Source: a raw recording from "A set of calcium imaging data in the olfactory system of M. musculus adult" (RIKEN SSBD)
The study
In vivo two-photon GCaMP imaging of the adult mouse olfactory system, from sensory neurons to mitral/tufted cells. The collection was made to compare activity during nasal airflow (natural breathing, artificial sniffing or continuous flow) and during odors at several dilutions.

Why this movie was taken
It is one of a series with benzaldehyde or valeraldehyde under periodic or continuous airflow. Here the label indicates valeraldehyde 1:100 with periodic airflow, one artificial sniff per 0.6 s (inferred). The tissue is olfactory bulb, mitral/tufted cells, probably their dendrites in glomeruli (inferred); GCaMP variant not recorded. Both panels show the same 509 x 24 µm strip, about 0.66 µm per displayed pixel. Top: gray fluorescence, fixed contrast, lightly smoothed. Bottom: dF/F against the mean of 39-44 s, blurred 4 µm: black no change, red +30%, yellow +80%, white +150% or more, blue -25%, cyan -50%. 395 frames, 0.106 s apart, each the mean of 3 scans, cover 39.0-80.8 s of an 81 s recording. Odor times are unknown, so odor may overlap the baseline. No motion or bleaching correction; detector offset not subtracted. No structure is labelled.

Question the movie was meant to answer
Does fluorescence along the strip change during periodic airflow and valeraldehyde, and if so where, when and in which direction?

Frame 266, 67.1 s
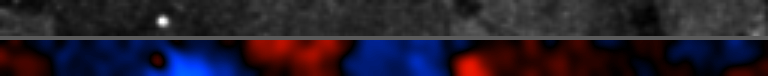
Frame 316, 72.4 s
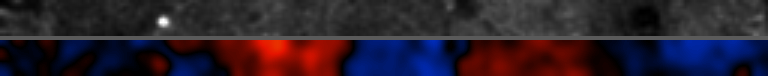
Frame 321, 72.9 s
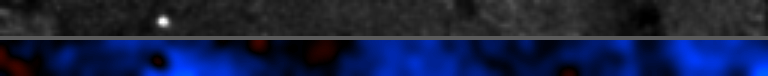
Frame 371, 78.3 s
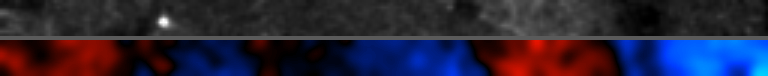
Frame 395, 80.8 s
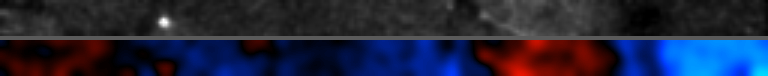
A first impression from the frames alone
When the sniff rhythm stops, neighbouring glomeruli move to opposite steady levels. The frames show the far end falling to about 30% below its mean by 73.7 s while tufts between the gaps rise to about 22% in the same 0.7 s. Both then hold to the end, with borders matching those seen during the odor response. Loss of drive explains a fall, but a sustained rise needs another cause, such as release from airflow-driven inhibition (inference). It suggests that airflow sets a standing level with a different sign in each glomerulus, in addition to evoking pulses. Companion recordings make the switch at the same time, which argues against random drift.

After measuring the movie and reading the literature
Neighbouring smell units shift oppositely when flow stops
About 18 seconds after odor onset, probably when nasal airflow is switched off, one stretch of a mouse olfactory bulb loses its signal in six of six recordings of one field, while its neighbours rise, fall or stay put in ways that differ between recordings.

The decisive test, switching airflow off without a preceding odor, is missing, and so are a flow log and a structural channel. The claim that airflow sets a standing level of fixed sign in each glomerulus also came out badly where it could be tested.

What is seen is solid. The strip crosses several territories of mitral/tufted dendrites, probably glomeruli (inferred). Just before 73 s in the main movie sniff-locked pulsing ends. The far end falls by 0.50 of baseline, the territory between the gaps rises by 0.36, the left one by 0.43, a central one falls by 0.34, and another hardly changes; pre-odor fluctuations reached about 0.1. Percentages depend on an unknown black level, but both display panels agree in sign. Only the far end truly holds: the rises decline by 2-3% of baseline per second.

In six of six movies, apparently of one field, the event comes 18.0-18.2 s after odor onset, and the far end falls. The stimulator switching off airflow is the likely cause, though inferred. Rhythm is not required, as two of two continuous-flow movies switch too.

Lateral movement cannot explain it: an imposed 3-pixel shift changes any region by under 5%, and by about 1% in the main movie. The registration measure underestimates shifts, texture correlation drops to 0.65 in one case, and axial movement is untestable. Opposite changes beside a stable territory, and reversal of sign in one territory between movies, make it unlikely.

Against a fixed sign: the left territory rises in three of six movies and is unchanged in three. The central one falls in four and rises in two. The between-gap one rises at the stop in three, was already rising in one, and collapses in two. Step profiles match within valeraldehyde (0.97-0.98) and within periodic benzaldehyde (1.00) but correlate at -0.37 to -0.51 between them. Odor identity is not the whole answer, since benzaldehyde with continuous flow resembles valeraldehyde (0.80). The state left by the odor is a better guess. Borders match odor borders beyond chance in only three of six movies. For the first reader, the between-gap territory ends above its pre-odor maximum in six of six, though by 0.01 and 0.07 in two. Release from flow-driven inhibition therefore remains possible but unproven.

The nearest opened paper, PMC3027679, already shows that removing nasal flow abolishes rhythm and silences most air-sensitive mitral/tufted units, while a minority still fire. What is left as new is the simultaneous, opposite, history-dependent change in neighbours. The likely source paper could not be read.

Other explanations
1. Airflow sets a standing level with its own sign in each glomerulus (first reader). FOR: A and D rise in 3 of 3 valeraldehyde movies, in both airflow modes; D ends above baseline in 6 of 6 and above its pre-odor maximum in 6 of 6 (by only 0.01 in 79 and 0.07 in main). AGAINST: A fails to rise in 3 of 6, B changes sign in 2 of 6, D falls in 2 of 6 and recovers only abruptly near 79.5-80 s. Needed test: odor-free flow on/off; it cannot be run. Strict form under 10%; as a contributor about 22%. 
2. Focal or brain movement from a pressure change. FOR: no structural channel; axial shift untestable; slow spot drift and changing spot area; texture correlation falls to 0.65 in one case. AGAINST: opposite signs, C stable, 3 px lateral shift too weak, texture contrast preserved in most regions, sign reversal within a territory between movies. About 6%. 
3. Drift, bleaching, random change. AGAINST: fixed delay 6 of 6; steps several times the pre-odor maximum change. About 1%. 
4. Valve switch or another stimulus rather than flow-off. FOR: times not logged. AGAINST: rhythm lost at the same moment in 4 of 4 periodic movies. About 8%. 
5. Display scaling or reference choice. Alters percentages; cannot reverse signs; dF/F and gray panels agree.

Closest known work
Nearest: PMC3027679 (Courtiol 2011, opened). Same: rat bulb with deodorized nasal flow off versus on; 12 of 45 mitral/tufted units air-sensitive; no slow rhythm without flow; 75% of air-sensitive units silent and 25% firing without rhythm when flow is off; continuous flow gives no slow rhythm. Differs: single units, no preceding odor. Left as new: simultaneous unequal and opposite changes in adjacent territories at flow-off after odor, and their variation with the preceding stimulus. 
PMC13116878 (opened): glomerulus-specific basal activity partly driven by airflow; nostril plug lowers it overall. Differs: awake, minutes-long, no fast step. 
PMC3166066 (opened): nerve block leaves rat bulb spontaneous activity unchanged on average, which speaks against general release from input-driven inhibition; it cites increased mitral firing after deafferentation in frog. 
PMC12506969 (opened): airflow engages bulb inhibitory neurons. 
Not opened, abstracts only: PMC3610170, PMC6397952, PMC3578271.

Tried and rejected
Lateral movement (spot, registration with a 1 px control, imposed 1 and 3 px shifts). Duplicate frames and saturation. Drift null. Display panel choice (both panels agree). Loss of rhythm as the cause (continuous-flow movies). Fixed immediate sign per territory. Odor identity alone (movie 72). General match of step and odor borders (3 of 6 only). Spot area is not a usable focus measure, because it follows surrounding brightness. 

Could the processing have made it? Averaging 3 scans (0.106 s) leaves the 0.6 s rhythm resolved and cannot create a step lasting 8 s. The excerpt starts at 39 s with flow apparently already on, so the no-flow level before odor is missing, and it stops 8 s after the event, so steadiness is untested beyond that. A single-plane 24 µm strip cannot exclude axial shift. All ten literature searches were used.

